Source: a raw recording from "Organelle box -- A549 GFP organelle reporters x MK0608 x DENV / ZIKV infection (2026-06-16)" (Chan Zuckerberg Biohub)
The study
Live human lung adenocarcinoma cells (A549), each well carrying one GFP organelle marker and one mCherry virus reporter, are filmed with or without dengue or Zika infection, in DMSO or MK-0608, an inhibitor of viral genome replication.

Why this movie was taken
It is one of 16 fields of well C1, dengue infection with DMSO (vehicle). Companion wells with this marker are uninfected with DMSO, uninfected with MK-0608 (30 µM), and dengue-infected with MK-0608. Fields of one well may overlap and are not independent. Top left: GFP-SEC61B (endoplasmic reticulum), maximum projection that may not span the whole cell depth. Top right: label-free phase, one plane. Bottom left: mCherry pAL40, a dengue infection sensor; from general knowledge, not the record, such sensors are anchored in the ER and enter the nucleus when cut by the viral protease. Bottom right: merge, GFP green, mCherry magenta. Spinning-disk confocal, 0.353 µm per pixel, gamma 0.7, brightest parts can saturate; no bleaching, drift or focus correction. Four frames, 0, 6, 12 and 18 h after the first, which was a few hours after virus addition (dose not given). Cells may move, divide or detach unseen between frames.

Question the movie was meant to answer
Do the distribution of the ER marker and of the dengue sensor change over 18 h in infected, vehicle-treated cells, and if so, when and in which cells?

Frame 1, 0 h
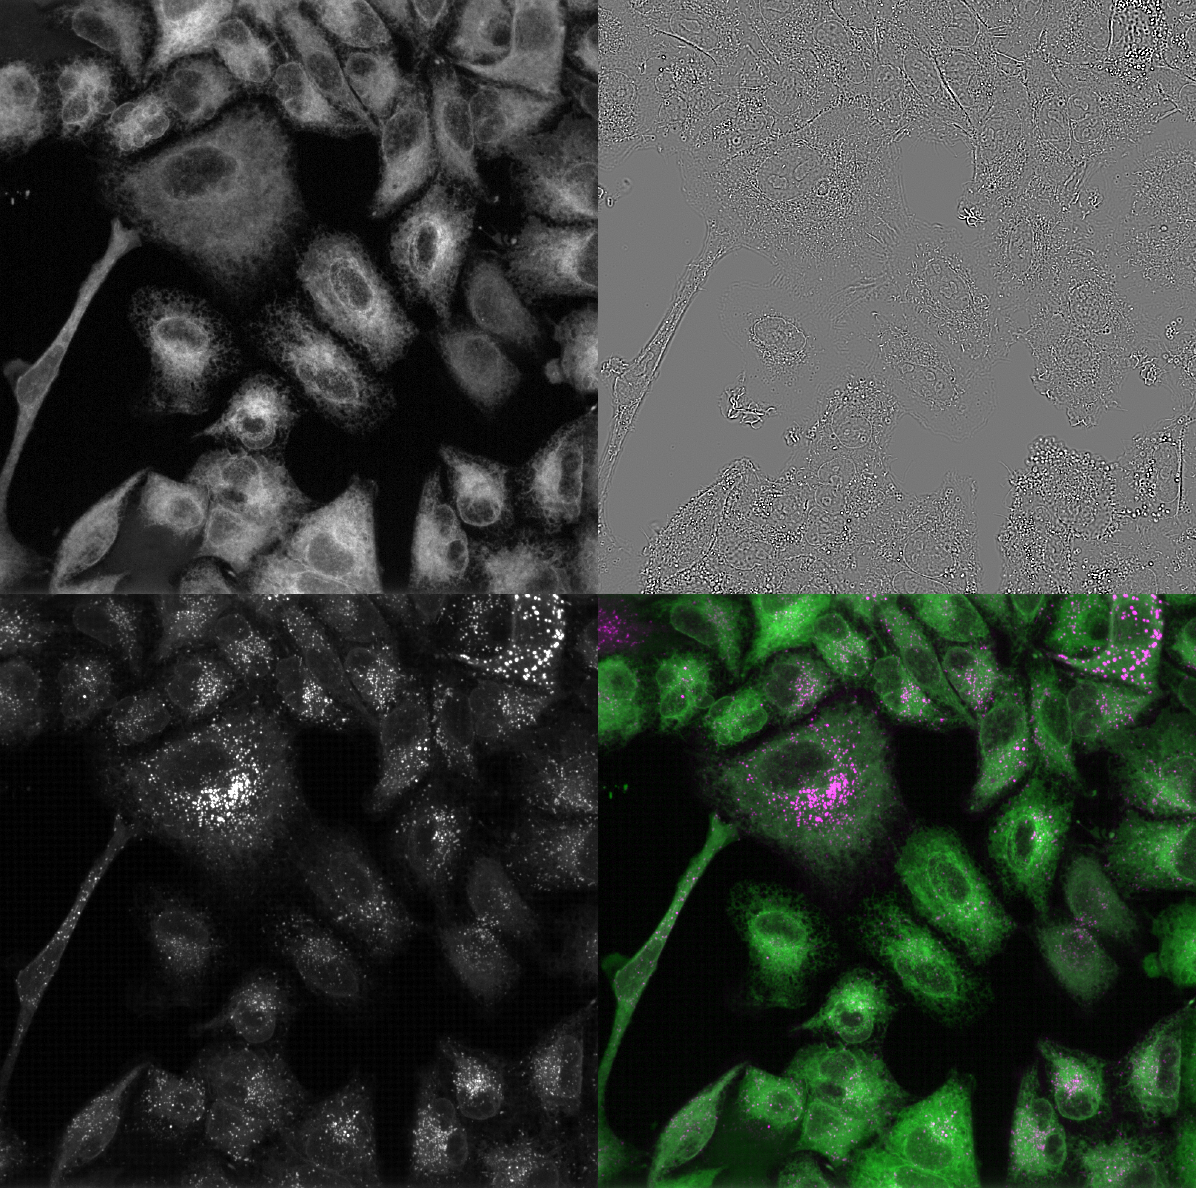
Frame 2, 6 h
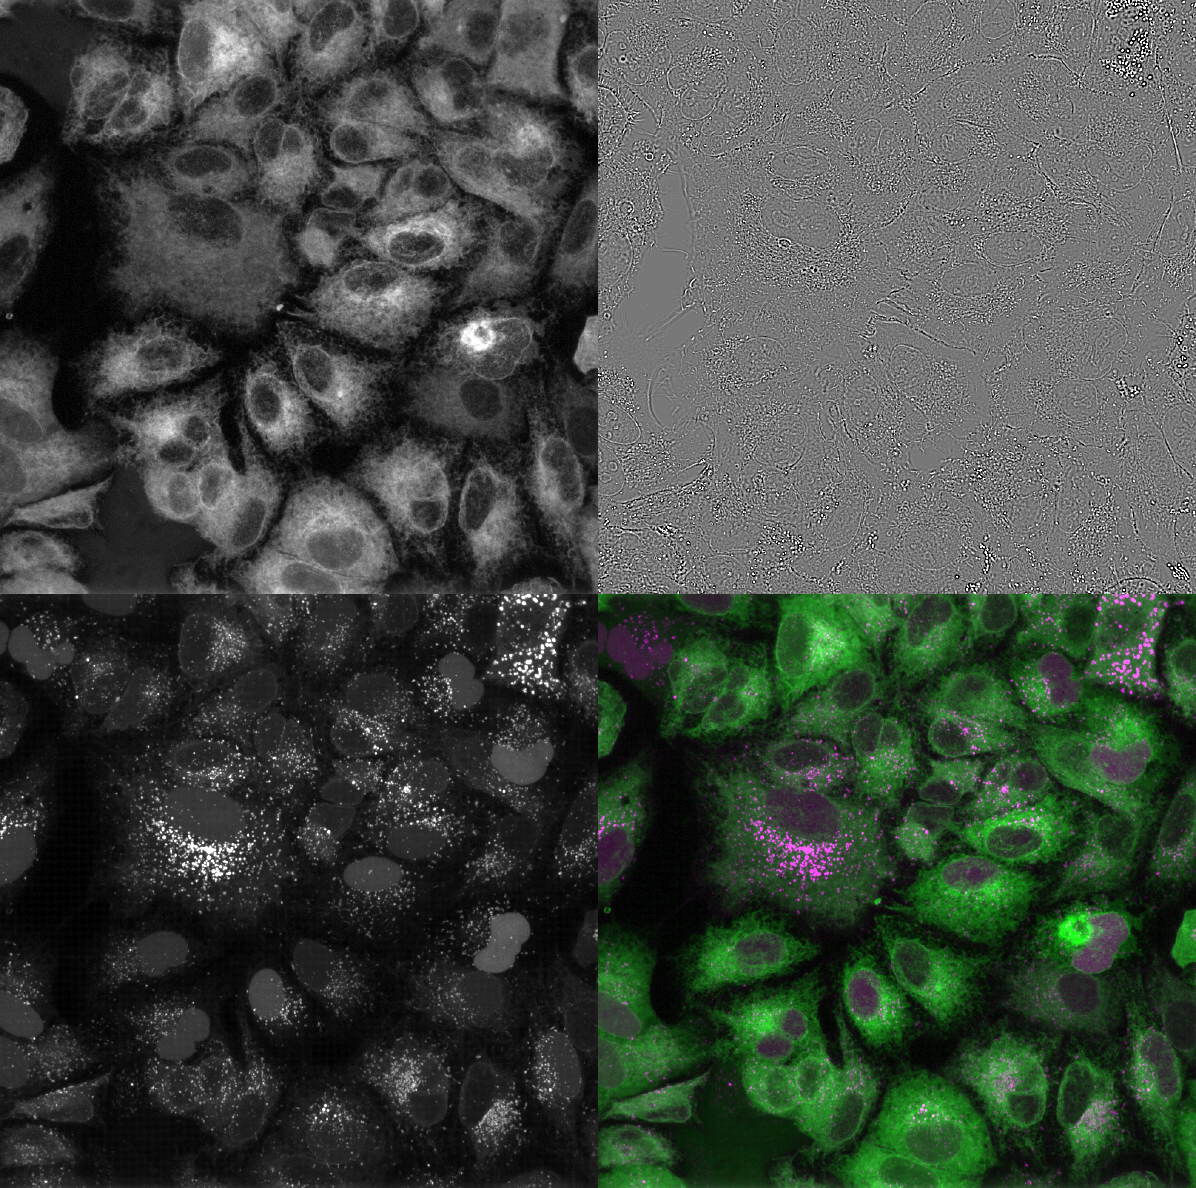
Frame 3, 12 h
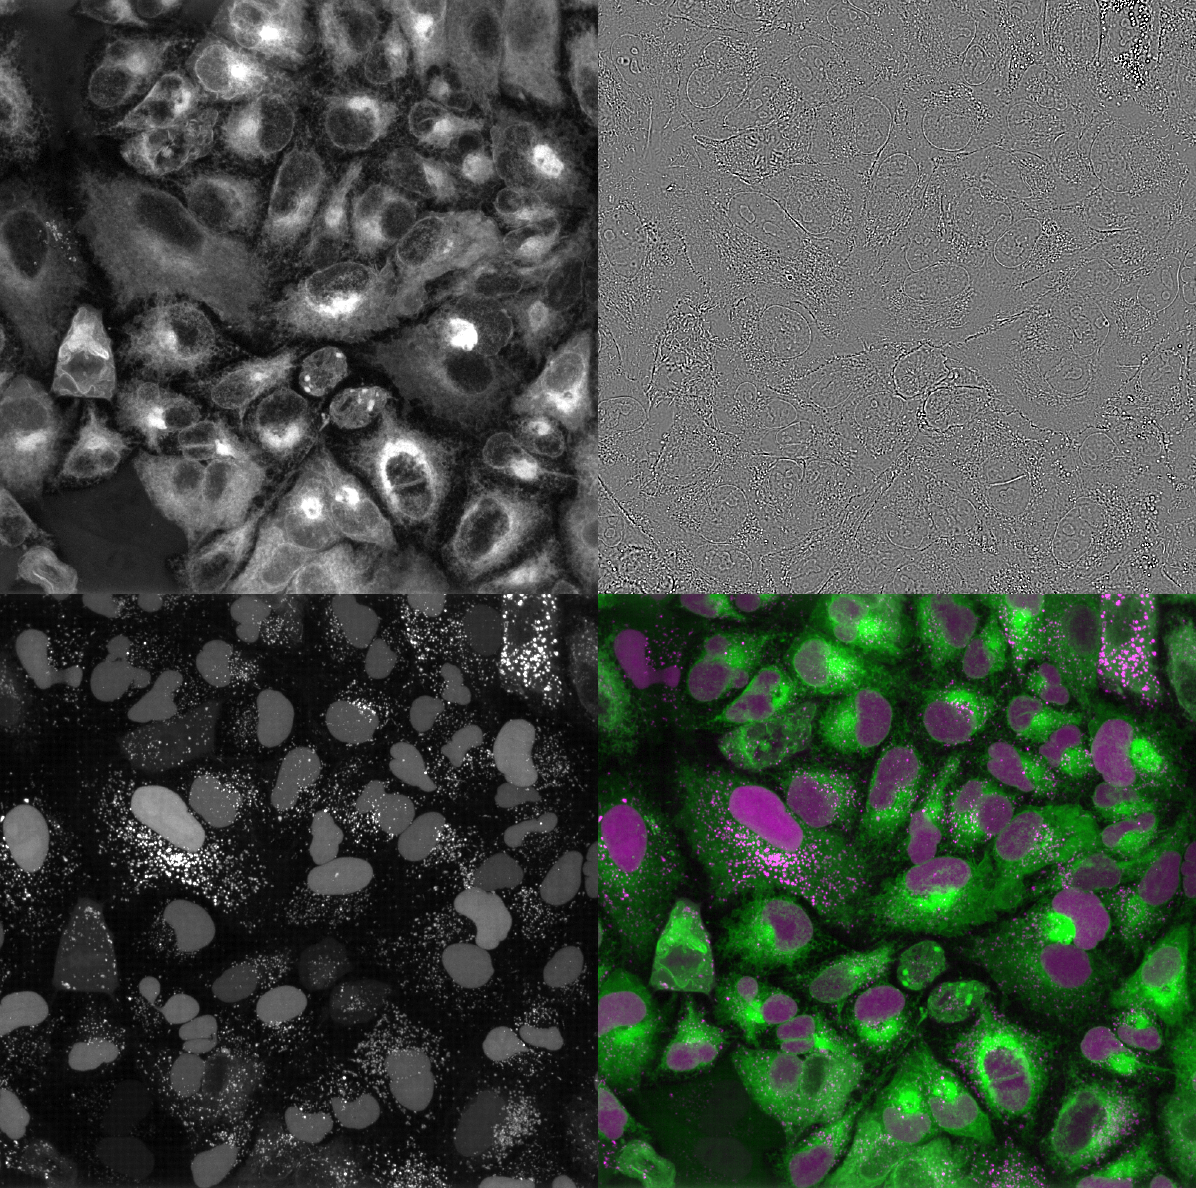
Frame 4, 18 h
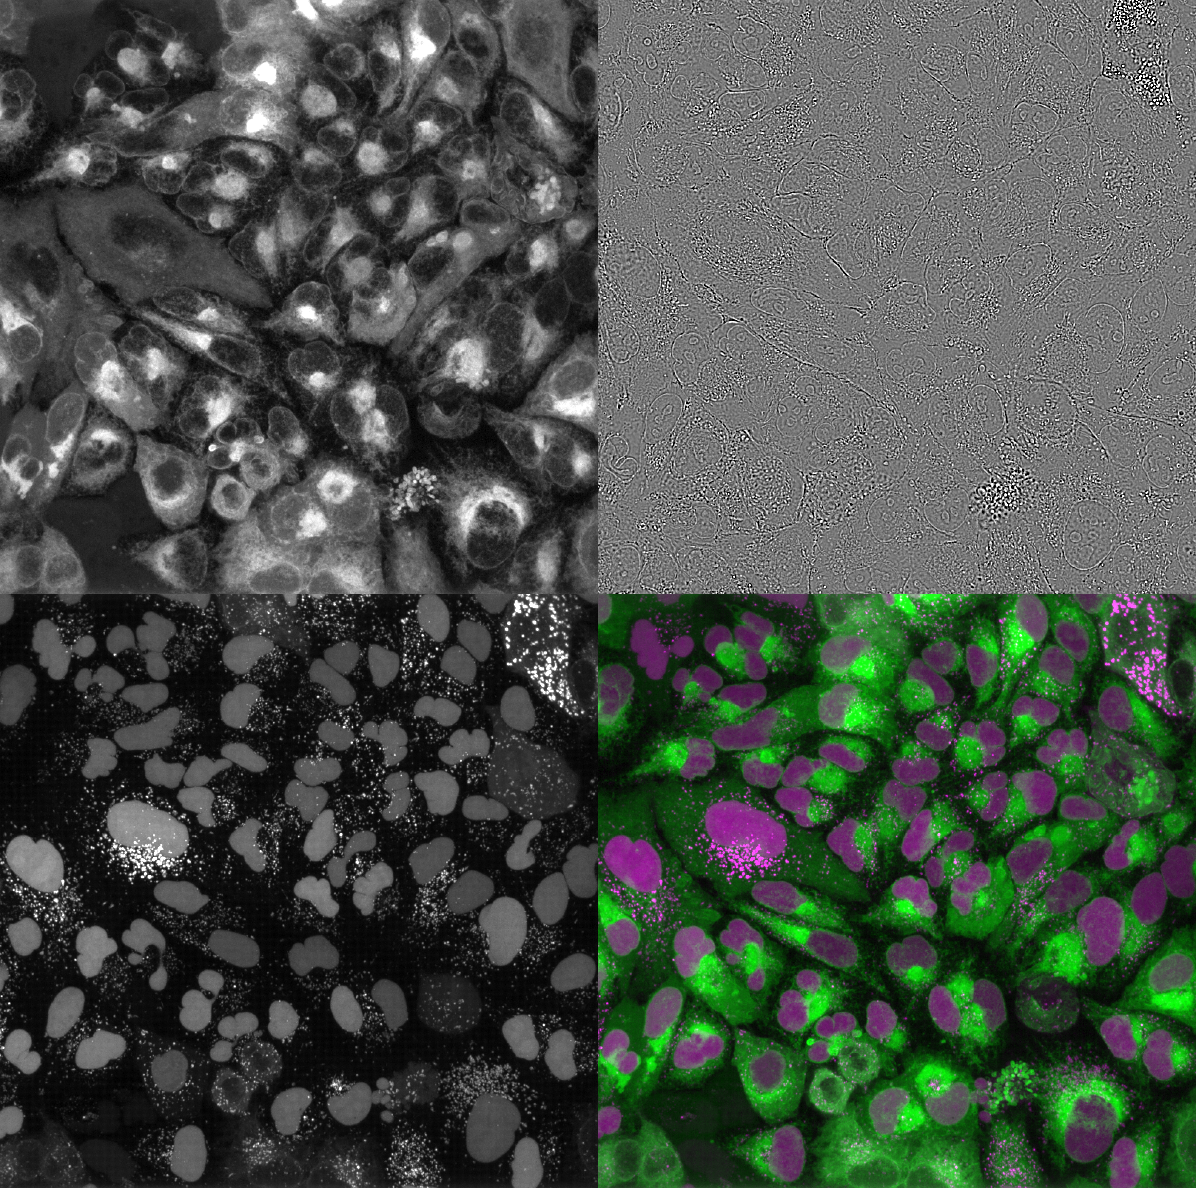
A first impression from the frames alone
The largest, flattest cells have the brightest nuclear sensor but no compact ER mass. Seen: the very large cell gains one of the strongest nuclear sensor signals by 12 h and keeps it at 18 h, while SEC61B stays thin and diffuse; the large cell at the edge also combines a bright nucleus, puncta and no obvious ER mass. Most smaller neighbours have condensed ER by then. Inference: protease reporting and ER collapse are separable within an infected, untreated well. Possible causes are dilution of viral membrane in a large cytoplasm, polyploid or senescent physiology, higher reporter supply, or low genome replication despite protease activity. The second cell makes this look like a class rather than a single oddity, but two cells are few.

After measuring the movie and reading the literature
Two big cells, not a big-cell rule
In one dengue-infected well, two very large neighbouring cells had the brightest infection signal in their field with little clumping of the endoplasmic reticulum, but of the largest tenth of nuclei only 5 of 23 lacked clumping, not detectably more than the 32 of 201 among the rest.

Dengue protease cuts an ER-anchored sensor so that it enters the nucleus, and infection draws the ER into a dense mass beside it. The first reader saw two large cells with bright nuclei but no mass and suggested a class.

The class fails its test. Across four fields of one infected well, 5 of the 23 largest nuclei lacked ER compaction at 18 h, against 32 of 201 others (3/17 against 24/149 at 12 h). Nuclear area did not predict compaction (rho 0.04 and 0.00), and most of the 18 largest nuclei have visible masses. The measure does detect compaction: it separates this well from one antiviral-treated field, 4.35 against 2.33. Only the extreme tail stays open: 2 of 5 nuclei above 300 µm² lack compaction against 35 of 219 (p=0.19), and both are the cells that prompted the idea.

The two cells are real. The large one has the largest nucleus measured, sensor at the top of the field and compaction of 2.0 then 1.3; the edge cell is milder (2.6, 2.2). A faint perinuclear patch is visible in the large cell, so 'no obvious mass' holds and 'none' does not.

Why is the nucleus bright? In the large cell, perinuclear reporter was already above the 99th percentile at 0 h, before nuclear entry, so supply is a sufficient, inferred reason there. It does not explain the edge cell (78th-90th percentile at 6 h) and is weak across cells (rho 0.26, 73 linked nuclei). A puncta-rich third cell stayed nuclear-negative. Why these cells do not condense their ER is untested.

What survives is modest. Among sensor-positive cells, brightness hardly predicts compaction (rho 0.10 and 0.01), although sensor and ER peak intensity are weakly positive overall and clearly so in one field (0.46, 0.53). At matched sensor brightness, 22 of 37 nuclei in one MK-0608 field lacked compaction against 25 of 152 here, so sensor entry and compaction can dissociate. That rests on one drug-treated field.

Could the projection produce it? Possibly: it may miss depth, and no z-stack is available. The per-cell ratio and the visible patch argue against this but do not exclude it.

Nearest work: PMC10754076 already describes Zika-infected cells with normal ER and no cluster. PMC9640912 reports a strong positive sensor-ER intensity correlation in dengue; here it is weak. The record reports none of this. Verdict: two outliers, best read as ordinary heterogeneity (0.70).

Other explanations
1. A real giant-cell state (diluted viral membrane, polyploid or senescent). For: 2 of 5 nuclei >300 µm² at 18 h lack compaction, both index cells. Against: the other three have compaction 5.5, 4.1 and 3.2, though the first looks like two touching nuclei; at 12 h 1 of 3. A crude whole-cell segmentation gives a positive size-compaction trend, rho 0.28-0.29, and lacks compaction in 1/17 vs 40/148 and 4/22 vs 54/193, opposite to the claim, but larger areas bias the ratio up. DNA content and senescence untested. Probability 0.12.

2. Low genome replication despite protease activity. For: one MK-0608 field shows the same dissociation at matched sensor level, 22/37 vs 25/152 lacking compaction. This is resemblance in a drug-treated well. Viral RNA or dsRNA cannot be tested here. Probability 0.08.

3. Projection artefact: mass outside the z range, or weak visibility in a dim flat cell. Untestable without z-stacks. The ratio uses the cell's own median and a faint patch is visible, which argues against it. Probability 0.10.

Display: sensor saturation is about 0.2% of pixels and mean signals rise rather than bleach.

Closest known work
Nearest: PMC10754076 (passages opened). ZIKV-infected cells are of three types: large perinuclear ER cluster, several small clusters, or normal ER network without a cluster; >80% have the large cluster at 32 hpi, and the Fig. 1G caption says the percentages are plotted. Same: infected cells without ER concentration are a minority. Different: Zika, marker RR-mNeonGreen, no protease sensor; no cell-size test in the passages read.

PMC9640912 (passages opened). FlavER, a dengue protease sensor plus ER marker in live single cells. Nuclear reporter and perinuclear ER intensity correlate strongly and positively (Fig. 8B by text). Same: nearly the same assay. Different: both colours on one construct, so shared expression may contribute (my inference). The like-for-like measure here, sensor vs ER peak intensity, is weakly positive (0.13-0.16), so the direction agrees and the strength differs.

PMC7399640 (not opened, abstract only): senescent monocytes are more susceptible to dengue; no ER or size readout in the abstract.

Left as new: only the per-cell comparison of sensor with SEC61B compaction in A549, and two giant outliers.

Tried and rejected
- Large cells as a class without ER mass: rejected.
- Brightest-sensor decile as less compact: rejected, 3/17 vs 24/149 and 3/22 vs 34/202.
- Reporter supply as the explanation for both cells: rejected after testing the edge cell; kept for the large cell only.
- Low SEC61B as a general cause of low compaction: not supported; ring mean vs compaction is about -0.25. The -0.6 with ring median is partly built in, since the median is the denominator.
- Puncta as a class marker: rejected; the puncta-rich top-right cell stays nuclear-negative.
- Area-sensor link under MK-0608: not seen in one field, rho 0.10, p=0.5, n=47.
- Loss of ER texture in the large cell: homogeneous to the eye at 18 h, but the measure fell only from 0.086 to 0.070.
Could not be run: z-stacks, viral RNA/dsRNA, DNA content, the other C1 fields, more D1 fields. Limits: sensor-negative nuclei are not segmented; lobed nuclei split or merge; nuclear area stands in for cell size; cells of one well are not independent, so p values are optimistic.

